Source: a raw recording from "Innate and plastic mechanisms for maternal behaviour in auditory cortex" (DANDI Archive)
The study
Isolated mouse pups emit ultrasonic distress calls, and virgin females can learn to retrieve them while co-housed with a mother and litter. The authors image excitatory or inhibitory neurons in the auditory cortex of females with different pup experience while playing tones, pup calls or calls altered in tempo. They ask how much of the sensitivity to calls is innate and how experience and oxytocin shape it.

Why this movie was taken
It is one of many recordings collected to compare responses across animals and sounds. It shows the left auditory cortex of a live, pup-experienced (co-housed) virgin female, C57BL/6, while pup calls with changed inter-syllable intervals were played. Sound times are not stored, so frames cannot be matched to calls. Two-photon imaging of a calcium indicator (type not recorded) in excitatory neurons; cells brighten as calcium rises with firing. One grey panel, 232 frames 0.256 s apart (59.14 s), an excerpt from raw frames 1137-1370 of 2020. Running mean of 3 frames (0.8 s), slight smoothing, fixed contrast, gamma 0.7; no motion or bleaching correction. Scale not recorded; the picture may be rotated or mirrored. The excerpt was not chosen for its content and may be uneventful.

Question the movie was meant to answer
Do excitatory neurons change in brightness during the playback period, and if so which ones, when and for how long?

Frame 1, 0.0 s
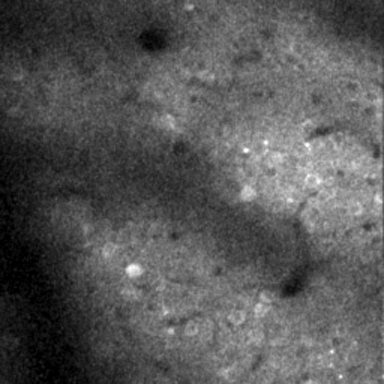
Excitatory neurons of the auditory cortex, probably mostly pyramidal cells, receive sound-driven input from thalamus and from neighbouring cortex, while local inhibitory cells, unlabelled here, keep their firing sparse and brief. Each burst of spikes opens voltage-gated calcium channels, and the indicator in the cytoplasm brightens within a fraction of a second, then fades over roughly a second or more as calcium is pumped out. The playback changes the gaps between pup-call syllables, asking whether neurons in a female experienced with pups accept only the natural tempo or a wider range.

At this moment most cells look quiet or only weakly active. Several somata below the broad dark band are faint rings, because the indicator fills the cytoplasm but is largely kept out of the nucleus. The haze around them is neuropil, the mixed dendrites and axons of many labelled cells. One soma is bright right across its nucleus; it may be firing, or it may be a heavily expressing or unhealthy cell with indicator in the nucleus, and only a change over time can separate these. The dark band is probably the shadow of a surface vessel, and the smaller dark spots and streaks are probably capillaries, deeper vessels or unlabelled cells.

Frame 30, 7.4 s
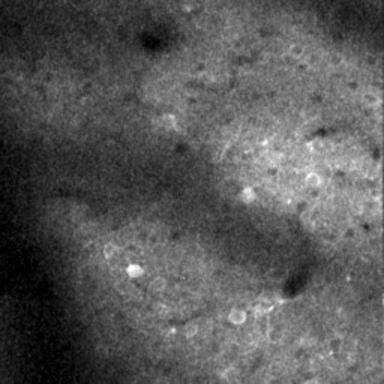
The tissue moves slightly in depth relative to the imaging plane, while activity below the vessel shadow may rise weakly. By 7.4 s several ring-shaped somata are crisper, a thin neurite appears beside the brightest neuropil, and some bright puncta there have faded. Vessel profiles, which carry no indicator, change too: a capillary streak has shrunk toward a spot. At 4.9 s the puncta and streak looked much as they did at the start, so the tissue probably shifts back and forth, perhaps with the animal's movements.

No neuron shows a clear calcium transient. The ring cell below the dark band brightens by about a fifth and a thin process in the small group beside the vessel nearly doubles from about 6.7 s. Their outlines sharpen, so focus could account for much of this. The neuropil, however, brightens diffusely by about 6 to 8% over the same second, which a slight refocusing explains less well than weak activity in many processes. The solid bright soma stays bright for over seven seconds with no clear decay, which favours heavy or nuclear indicator over a single burst, though sustained firing remains possible.

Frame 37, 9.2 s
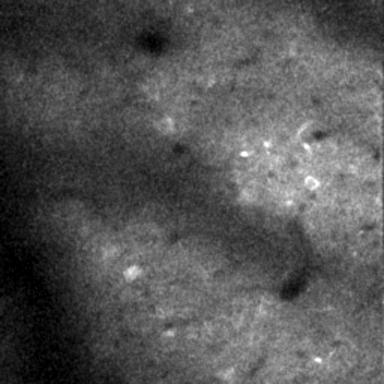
A process and several puncta in the brightest neuropil brighten first, then the tissue moves, and one neuron may then fire. From 8.2 to 8.7 s a curved process beside the capillary and nearby puncta light up together, which could be a calcium transient in dendrites or axons, or processes entering a new plane. The plane does change: ring-shaped somata below the vessel shadow blur into haze and the solid bright soma and the one just across the shadow dim with them, which loss of focus explains better than calcium being cleared. The picture also slips sideways, but mainly from about 8.7 s, after the process had begun to brighten, so activity there cannot be dismissed as movement.

The ring cell in the bright neuropil is the best somatic candidate so far. It had faded to a diffuse patch by 9.0 s, then lit up as a small, crisp ring by 9.2 s, while most nearby puncta changed much less. Small vessel profiles still shift, however, so a cell edge or a second soma entering the plane remains possible; a fade over the next second or two in a steady plane would favour firing.

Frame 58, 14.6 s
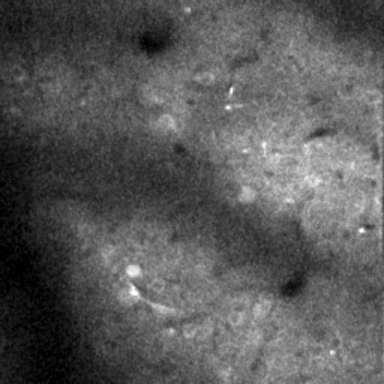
Two neurons probably fire. The ring cell in the bright neuropil brightens by about 30% to a peak at 9.7 to 10.2 s, then falls to a pale patch by 11.0 s, about as fast as calcium is cleared after a few spikes. The neuropil around it stays flat, and at 13.8 s a faint neurite across the shadow is back much as at 10.2 s, suggesting a similar depth, yet the ring is now clearly dimmer. Focus alone therefore fits less well.

Just below the solid bright soma, a second neuron and its thick tapering dendrite light up from 9.7 to 10.5 s, the soma by about 80%. The dendrite is nearly back to rest by 12.0 s while the soma is still fading, as expected of a thin process that clears calcium faster. Both rise again within about half a second from 13.6 s, the soma to about twice its resting brightness. The tissue also slides sideways and neighbouring ring somata reappear, so depth contributes. Nevertheless, at about 1.4 s the surrounding vessels looked much as at 10.5 s and this neuron did not stand out, which favours firing.

Short neurites lighting up across the shadow at 14.6 s could be active or newly in plane. The solid soma remains bright, further favouring heavy or nuclear indicator.

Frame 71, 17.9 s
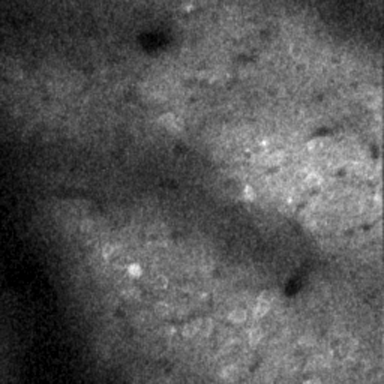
The neuron below the solid bright soma clears the calcium from its second burst. Its dendrite dims first, shrinking to a short distal patch by 15.6 s, while the soma is still bright at 15.9 s and lingers as haze until about 17.4 s. A small-calibre dendrite clearing faster than its soma would give this order. The tissue is also drifting, and a tilted process sliding out of the optical section could vanish in pieces, so depth may shape the loss. It is less likely to be the main cause, because at about 2 s the vessels nearby looked much as at 15.4 s and this neuron did not stand out.

The short neurites across the shadow peak around 15 s and are gone by 16.4 s. Calcium clearance could act that fast, but they leave no resting trace, so a shift in depth remains possible. Capillary streaks do sharpen from 16.4 s. The neuropil below the shadow is meanwhile up to about a tenth brighter near 15 to 16 s, a weak rise shared by many processes.

Ring somata below the shadow come and go without a shared flash. The solid soma looks smaller and rounder at 17.9 s, probably cut at a different level, and still shows no clear calcium decay.

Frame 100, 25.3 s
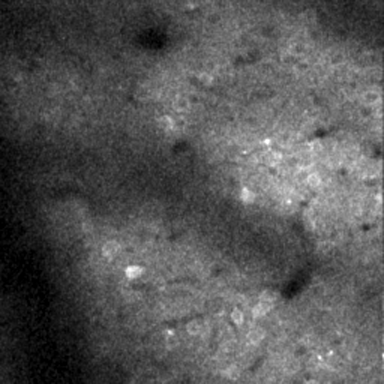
The imaged tissue keeps shifting in depth, and no excitatory soma shows a clear calcium transient. Around 20.5 s puncta in the brightest neuropil dim while one there stretches into a short streak and a nearby ring soma widens to an oval. By 22.8 s the puncta are bright again, as expected if the plane moved through and came back.

A short, intense neurite below the cluster of ring somata is the best activity candidate: it brightens from about 19.5 s, peaks near 20.7 s, shrinks to a spot by 21.5 s and is gone by 22.8 s. Local calcium entry could last that long, but it rises as gradually as it falls and a faint streak beside it appears and vanishes too, so a process crossing the plane is at least as likely.

The solid soma stays bright but broadens sideways by 25.3 s, probably as its dendritic base or a neighbour enters the plane. The ring in the bright neuropil changes size and sharpness, but its brightness stays within a few per cent of rest. These depth shifts never reproduce the rise of about 30% near 10 s, which supports the earlier reading of a short burst there.

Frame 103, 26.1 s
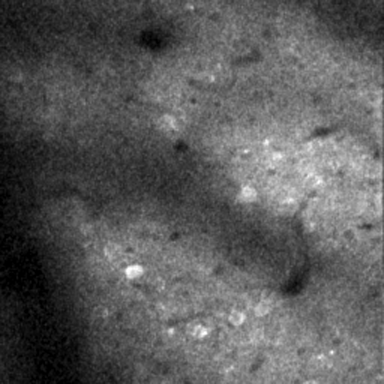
A local burst of activity begins below the vessel shadow, with one neuron in the cluster of ring somata leading it. This cell stays a faint ring through 25.9 s, then brightens by about half in one step by 26.1 s around a still-dark nucleus, as expected when spikes let calcium into the cytoplasm. The averaging over three frames blurs the true onset.

It is not alone. In the same step a soma at the dim edge of the tissue, on the far side of the solid soma, also lights up by about half. The neuropil below the shadow, the mixed processes of many cells, brightens by about a tenth, while that above changes less. Shared input to this patch of cortex would do this.

The tissue may also be changing depth: the neighbouring ring rounds out, the oval soma beside the vessel fades, puncta in the bright neuropil dim and a capillary lengthens into a streak. Those changes build over several frames, whereas the two somata jump in one step, which favours firing. A decay over the next second or so, with the ring still visible, would support a transient. The solid soma stays bright and broad, gaining no more than its surroundings.

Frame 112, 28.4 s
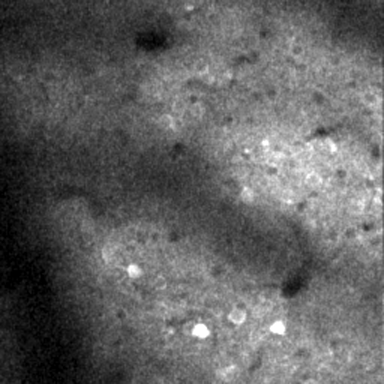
Activity sweeps this piece of cortex twice, and the second wave drives two neurons below the vessel shadow very hard. The first wave peaks at 26.6 s: the cluster cell reaches about twice its resting brightness, the middle ring and an edge soma brighten with it, and the neuropil below the shadow is up by about 15 to 20%. All fade over the next second, the cluster cell to a faint outline by 27.6 s. A soma further below lights up abruptly at 26.9 to 27.4 s and fades slowly. A thin neurite by the vessel appears around 27 s, perhaps through a change in depth.

By 28.2 s the cluster cell brightens again, and a second soma beyond the middle ring appears where almost nothing stood out at 27.6 s. Both are much brighter at 28.4 s, so intense that their dark nuclei are hidden. The neuropil across nearly the whole field brightens at the same moment, by roughly 10 to 20%, and the middle ring starts to rise, so this is a population event with a few strongly driven cells. The solid soma does not share it, so a change in illumination or focus is an unlikely cause. Cortical neuropil signals pool the activity of many axons and dendrites (PMC5519560). A call, spontaneous network activity or the animal's arousal could supply the shared input; no sound time is available to choose.

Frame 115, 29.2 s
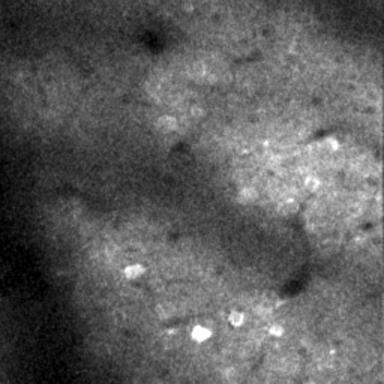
The population event peaks, and many excitatory neurons join it. Between 28.4 and 28.9 s the neuropil is about 15 to 25% brighter over nearly the whole field, back close to rest about half a second later. Two ring somata above the shadow brighten by 70 to 80%, a soma under the vessel in the bright neuropil by about 65%, an edge soma below the shadow strongly, and the middle ring, around a still-dark nucleus, by more than twice its surroundings' share. They peak together at 28.7 to 28.9 s and are falling by 29.2 s. The field hardly slips sideways until 29.2 s, so synchronous firing explains this better than a shift in depth. Shared input, whether from sound, spontaneous network activity or arousal, would recruit cells this way.

The two strongest neurons now part ways. The cluster cell stays intensely bright through 29.2 s, consistent with continued spiking or a large calcium load still being cleared, though its brightness exceeds the display range and could hide a partial decay. The second soma peaks at 28.7 s, then dims by 29.2 s, about the speed expected after a short burst. The solid soma broadens and a capillary near the cluster lengthens by 29.2 s, so the tissue then begins to move, perhaps with the animal.

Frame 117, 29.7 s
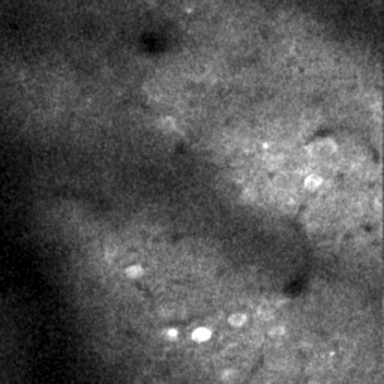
The cluster cell below the vessel shadow still holds a high calcium load, now about 1.5 s after its jump at 28.2 s, so it probably fired a prolonged burst or is still spiking. It remains saturated while its outline smooths into an oval, so any early decay is hidden. The second soma fades further to a faint patch by 29.7 s, and the middle ring and the neuropil fall in step with it. That shared decay is what calcium clearance after a brief population event would give, so the middle ring probably fired too, though its widening outline shows that focus also changes.

A small structure beside the cluster cell rises stepwise from a faint spot to an intense, compact one. It could be an active dendrite in cross-section or the cap of another firing soma, but the adjacent capillary streak fades as it appears, so it may simply be entering the plane.

The tissue is clearly moving: the picture slips sideways, the soma under the vessel in the bright neuropil opens into a large, fading ring, and the solid soma dims. The ring cell in the bright neuropil is brightest here, about a fifth above rest, after climbing since 28.4 s; weak firing or focus could explain it.

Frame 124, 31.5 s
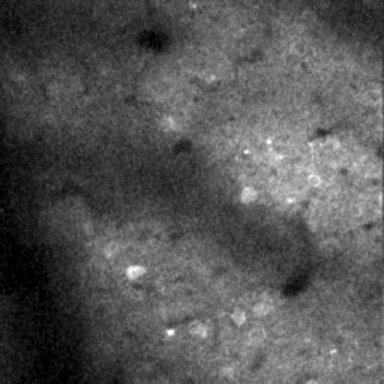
The cluster cell below the vessel shadow clears its calcium load, strengthening the case that it fired a prolonged burst. Its saturated oval breaks into uneven lobes by 30.2 s, dims steadily through 31.0 s and ends at 31.5 s as a faint, patchy ring, still about 30% above rest. Most of the visible fall takes about 1.5 s, consistent with spiking that stopped near 30 s followed by pumping and buffering. The soma's outline persists, so it has not simply left the plane, though focus may hasten the fade. The second soma tapers smoothly to near rest by about 31 s, as a clearing transient should.

Depth does change: the middle ring becomes a small, filled, angular profile without getting much brighter, probably a cut through cytoplasm beyond its nucleus. A pale soma across the shadow emerges and stays, while the large ring under the vessel disappears.

The compact structure beside the cluster cell shrinks over the same second, leaving an intense core. Its overall fall runs parallel to the cluster cell's, so it may be active as well, but it brightened a second later, which makes it less likely to be that cell's dendrite. The solid soma is brighter and broader again, more likely focus than firing.

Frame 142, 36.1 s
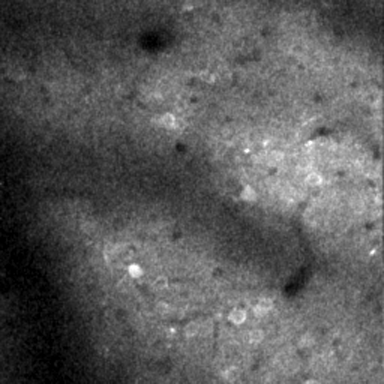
The cluster cell below the vessel shadow has returned to a quiet state. It stays faint from 33.0 s and is a pale ring with a dark nucleus at 36.1 s, so it was still in the plane when its calcium fell. This is the check earlier notes asked for, and it makes the long burst from about 28 to 30 s the firmest activity in the movie so far. No other soma shows a clear transient.

The tissue swings in depth instead. The solid soma is broad at 31.5 and 34.6 s but small and round at 33.0 and 36.1 s, and the compact structure beside the cluster cell is brighter in the first state and dimmer in the second. Their shared rhythm favours a neurite or cell edge crossing the plane over firing. The middle ring regains its dark nucleus, as expected of a cut through its centre.

A short, intense process appears beyond the shadow only at 36.1 s; it could be active or newly in plane.

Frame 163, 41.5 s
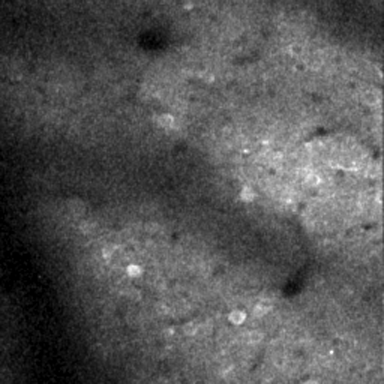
Part of one neuron's dendrite or axon probably undergoes a calcium transient in the bright neuropil. A curved process beside the capillary, faint at 36.1 s, is intense by 36.9 s together with a spot at its near end and a separate punctum. All three are still bright at 37.9 s, then fall almost to their starting level by 39.7 s. Their faint traces persist before and after, and the nearby ring soma does not flare, so depth movement alone fits poorly. They may be cuts through one neuron's arbor, loaded by back-propagating or local dendritic spikes. The curved process noted near 8.7 s may be the same one, so activity could have contributed then too.

The transient coincides with activity elsewhere. The neuropil below the shadow brightens by about 10 to 15% near 36.6 s, strongest in a patch beside the solid soma. The middle ring of the cluster rises by about a quarter from 35.8 to 37.4 s and stays high until about 40.5 s, dimming by 41.5 s. Vessels around it looked much the same at 35.1 s, when it was clearly dimmer, so sustained or repeated firing is more likely than focus.

The tissue still moves. The intense process beyond the shadow vanishes and returns around 40.2 to 40.5 s, and a branching neurite appears by 41.5 s; both remain ambiguous.

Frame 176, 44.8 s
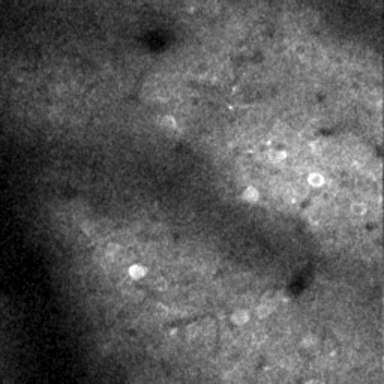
The ring cell in the bright neuropil may be starting a calcium transient, but the tissue is changing depth at the same time. The cell is diffuse at 42.5 s, a clear ring by 43.0 s, slightly brighter through 44.3 s, then intense and crisp around a still-dark nucleus at 44.8 s. Cytoplasmic calcium entry would look like this. However, a neighbouring soma, a fainter ring and a thin neurite beyond them also emerge by 44.8 s, and the solid soma broadens. Below the shadow, the bright ring soma becomes a dimmer, filled disc by 44.3 s, as if cut beyond its nucleus. Focus therefore explains the group's emergence; the ring cell's extra brightness makes firing plausible, and decay with its outline still visible would support it.

The branching neurite from 41.5 s persists at 42.0 s and is gone by 42.5 s. Brief activity or plane crossing could cause this, as with the curved process seen at the tissue edge only at 42.0 s. The cluster neurons show no new burst.

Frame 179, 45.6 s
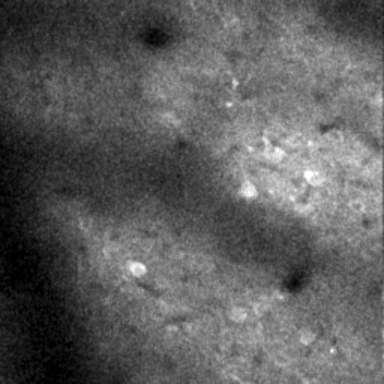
A new rise in activity builds above the vessel shadow while the tissue slides, so the decay that would have confirmed a transient in the bright-neuropil ring cell cannot be read cleanly. The neuropil there brightens steadily through 45.6 s, and the rounded soma beside the shadow brightens with it, by roughly a sixth. The ring cell stays bright: its ring, still closed at 45.1 s, pales by 45.3 s as one edge swells, and by 45.6 s that edge is an intense compact patch beside a fainter, distorted ring. The patch could be early calcium in a dendritic base, or an overlapping structure entering the plane.

Movement is real: the whole picture slips sideways, the soma beside the shadow becomes triangular with a thin process at its tip, probably the base of a pyramidal cell's dendrite, the fainter ring shrinks, and one capillary breaks up as another emerges beside the solid soma. A beaded neurite above the shadow brightens to 45.3 s, where the short neurites lit up near 15 s. Its return at the start of a neuropil rise, as before, favours activity, though a plane crossing remains possible. The cluster neurons show no new burst.

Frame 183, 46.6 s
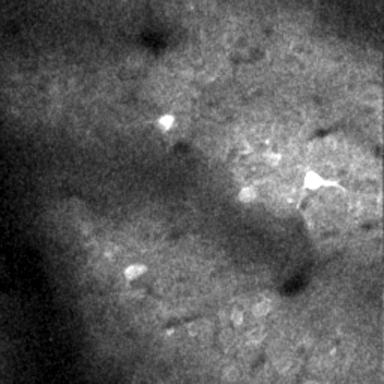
A population event peaks above the vessel shadow and drives two neurons strongly. The neuropil there is about 20% brighter at 46.1 s, roughly twice the rise in the lower part of the field, and the soma under the vessel that joined the event near 28.9 s brightens again. At 45.8 s the ring cell in the bright neuropil is a closed, brighter ring; by 46.1 s the soma saturates and a curved process beside it, probably a dendrite, lights up. Its neighbours do not share so large a step, so focus alone fits poorly. The patch at 45.6 s was probably early calcium entry.

A second neuron, across the shadow, goes from a pale patch at 45.8 s to an intense, compact soma by 46.6 s, about twice its resting brightness. Its rise takes little longer than the averaging of the frames, so it too probably fired. Shared input could recruit both cells and the neuropil, whether from sound, spontaneous network activity or arousal.

The tissue slips back sideways over the same second, ring somata and capillaries below the shadow emerge, and the solid soma broadens, so the animal may have moved and focus contributes to the details. Cluster neurons show no burst.

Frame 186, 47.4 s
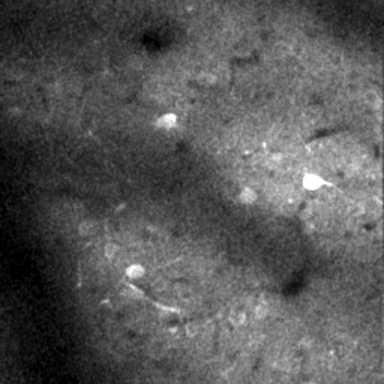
The burst-firing neuron in the bright neuropil still holds a high calcium load, about 1.3 s after it saturated at 46.1 s, so it probably fired a prolonged burst or is still spiking. Its soma remains saturated as the outline rounds, which hides any early decay. Its thicker dendrite thins and shortens, and the finer one below is lost by 47.1 s. Small dendrites can clear calcium faster than somata, though depth may help remove them. The neuropil is already back near rest, so this cell outlasts the population event.

The second neuron, across the shadow, is fading by 47.4 s after peaking near 46.6 s, as expected of calcium clearing after a shorter burst, although its broadening outline shows some change in focus.

The neuron below the solid soma reappears with its long dendrite by 47.1 s, the dendrite brightening by nearly half in about half a second. It did the same near 10 and 14 s, so a further small burst is plausible. Several thin neurites appear at once, the solid soma shrinks from broad to round, the middle ring regains a dark nucleus and one capillary sharpens as another fades, so a depth change could also bring it in.

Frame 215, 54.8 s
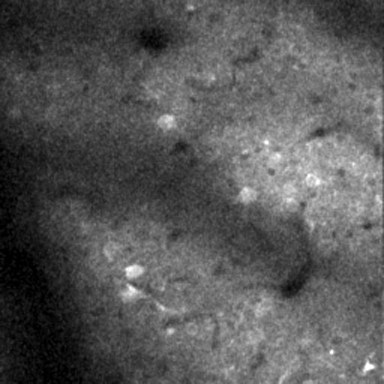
The burst-firing neuron in the bright neuropil clears its calcium load, confirming the transient. Its soma stays saturated or nearly so through 49.9 s, almost 4 s after the jump at 46.1 s, then dims by 51.2 s to an open ring around a dark nucleus at 52.2 s. It brightens again to a peak near 53.2 s and is a pale ring by 54.8 s, probably a second, smaller burst. This is the longest episode so far, suggesting prolonged or repeated spiking. The second neuron, across the shadow, fades to a pale disc, with small rebounds near 50 and 54.5 s.

The neuron below the solid soma probably fires twice more. Its soma and long dendrite rise within about half a second to peaks near 49.9 and 54.0 s, the soma to more than twice rest. Each time the dendrite fades within about 1.5 s while the soma dims more slowly and never quite disappears between bursts. Sharp rises with slow falls, dendrite first, fit calcium better than rocking in depth. A separate thin neurite beside the solid soma appears at the same two moments; it may belong to the same cell, or a depth shift may add to the picture.

A branched neurite flashes at 48.4 s and fades over a second or so, and an angular structure near the tissue edge is brightening at 54.8 s; both may be active. The cluster neurons stay quiet.

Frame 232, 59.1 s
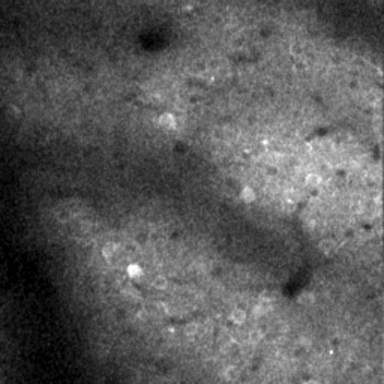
Two ring neurons near the vessel below the shadow probably fire modestly as the movie ends. The middle ring of the cluster emerges at 56.8 s, brightens by about a quarter around a dark nucleus to 58.4 s, and is slightly dimmer by 59.1 s. A second ring, right beside the vessel, is the stronger candidate: it rises from almost nothing at 57.6 s to nearly double its resting brightness at 58.4 s and is clearly falling by 59.1 s. The neuropil rises weakly at the same time. A depth shift may contribute, since the field slips slightly.

Elsewhere calcium is being cleared. The neuron below the solid soma loses its long dendrite by 56.3 s and its soma fades to haze over the same period, completing its last transient. The angular structure near the tissue edge peaks at 55.3 s and fades until about 57.6 s, probably an active soma or dendrite cut obliquely. The burst-firing neuron in the bright neuropil brightens modestly near 56 s and ends as a pale ring. The solid soma rounds up without decaying.

Across the movie, strong firing is limited to a handful of cells for one to several seconds, but brief rises in the neuropil show that larger groups are active together at times. None of it can be linked to particular calls.

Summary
Excitatory neurons in auditory cortex integrate thalamic and local cortical input under inhibitory control. Spikes admit calcium, so the indicator brightens quickly and fades as calcium is buffered and pumped out. Most somata here stayed faint rings for most of the minute, but activity also came in brief shared events. The neuropil, which pools many axons and dendrites (PMC5519560), rose below the vessel shadow at 26.6 s, across nearly the whole field at 28.4–28.9 s, and mainly above the shadow at 46.1 s, by about 15–25%. Weaker rises came near 7, 15–16 and 36.6 s.

Five neurons gave strong transients. The cluster cell fired at 26.1–27.6 s and again from 28.2 s, nearly back to rest by 31.5 s. A second soma below the shadow rose with it at 28.2 s and cleared by about 31 s. The ring cell in the bright neuropil fired near 10 s, then from 46.1 to 52.2 s. A neuron across the shadow fired at 46.1–46.6 s. The neuron below the solid soma lit up with its dendrite near 10.5, 14.3, 49.9 and 54.0 s. The tissue also slid and rocked in depth, which explains many smaller appearances and losses.

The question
The movie answers partly. Yes, excitatory neurons change brightness during the playback period. The cluster cell's main episode lasted about 3 s (28.2–31.5 s), the second soma's about 1.3 s at half height, and the bright-neuropil cell's about 6 s. At 28.7–28.9 s several more cells joined briefly: the middle ring, two rings above the shadow, a soma under the vessel and one at the tissue edge. The middle ring was also raised from about 36.5 to 40.5 s.

The shared rises differ in place from one event to the next and largely spare the solid soma, so they are unlikely to be changes in illumination. A comparable recording from another co-housed female in the dataset also shows brief, wide rises. Saturation hides peak size, and movement blurs small events. Without sound times, none of this can be attributed to calls or tempo, or separated from spontaneous or arousal-related activity.

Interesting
1. Population events with a few strongly driven cells. Neuropil over most of the field brightened for under a second or so at 28.7 s, while the cluster cell stayed loaded for about 3 s and the second soma for half that. At 46.1 s the upper half was favoured and different cells fired. Shared input acting on cells with different inhibition or excitability could explain this. Confidence is fairly high that the events were neural, low on their cause. Sound timing, pupil and movement tracking, and repeated trials would test it.

2. A dendrite that fades before its soma. The neuron below the solid soma brightened with its long dendrite in repeated episodes, and the dendrite faded first each time. At other moments with similar vessel profiles the cell was dim. This suggests bursts invading the dendrite, with faster calcium clearance in the thinner process. Confidence is moderate, because the tissue moved. Volumetric imaging with a structural second marker would settle it.

3. A neurite event without an obvious somatic one. A curved process and two spots brightened together at 36.4–38.1 s while the nearby ring soma did not. This could be local dendritic spiking, or an axon or dendrite of a cell outside the plane. Confidence is moderate that it was calcium, low on the cause. Sparse labelling with simultaneous soma and dendrite imaging would help.

4. A persistently bright soma with a filled nucleus. It never decayed clearly from 0.0 to 59.1 s, which suggests nuclear indicator, heavy expression or poor health. Confidence is fairly high that it was not one burst. A structural marker, evoked-response tests and later histology could distinguish these.

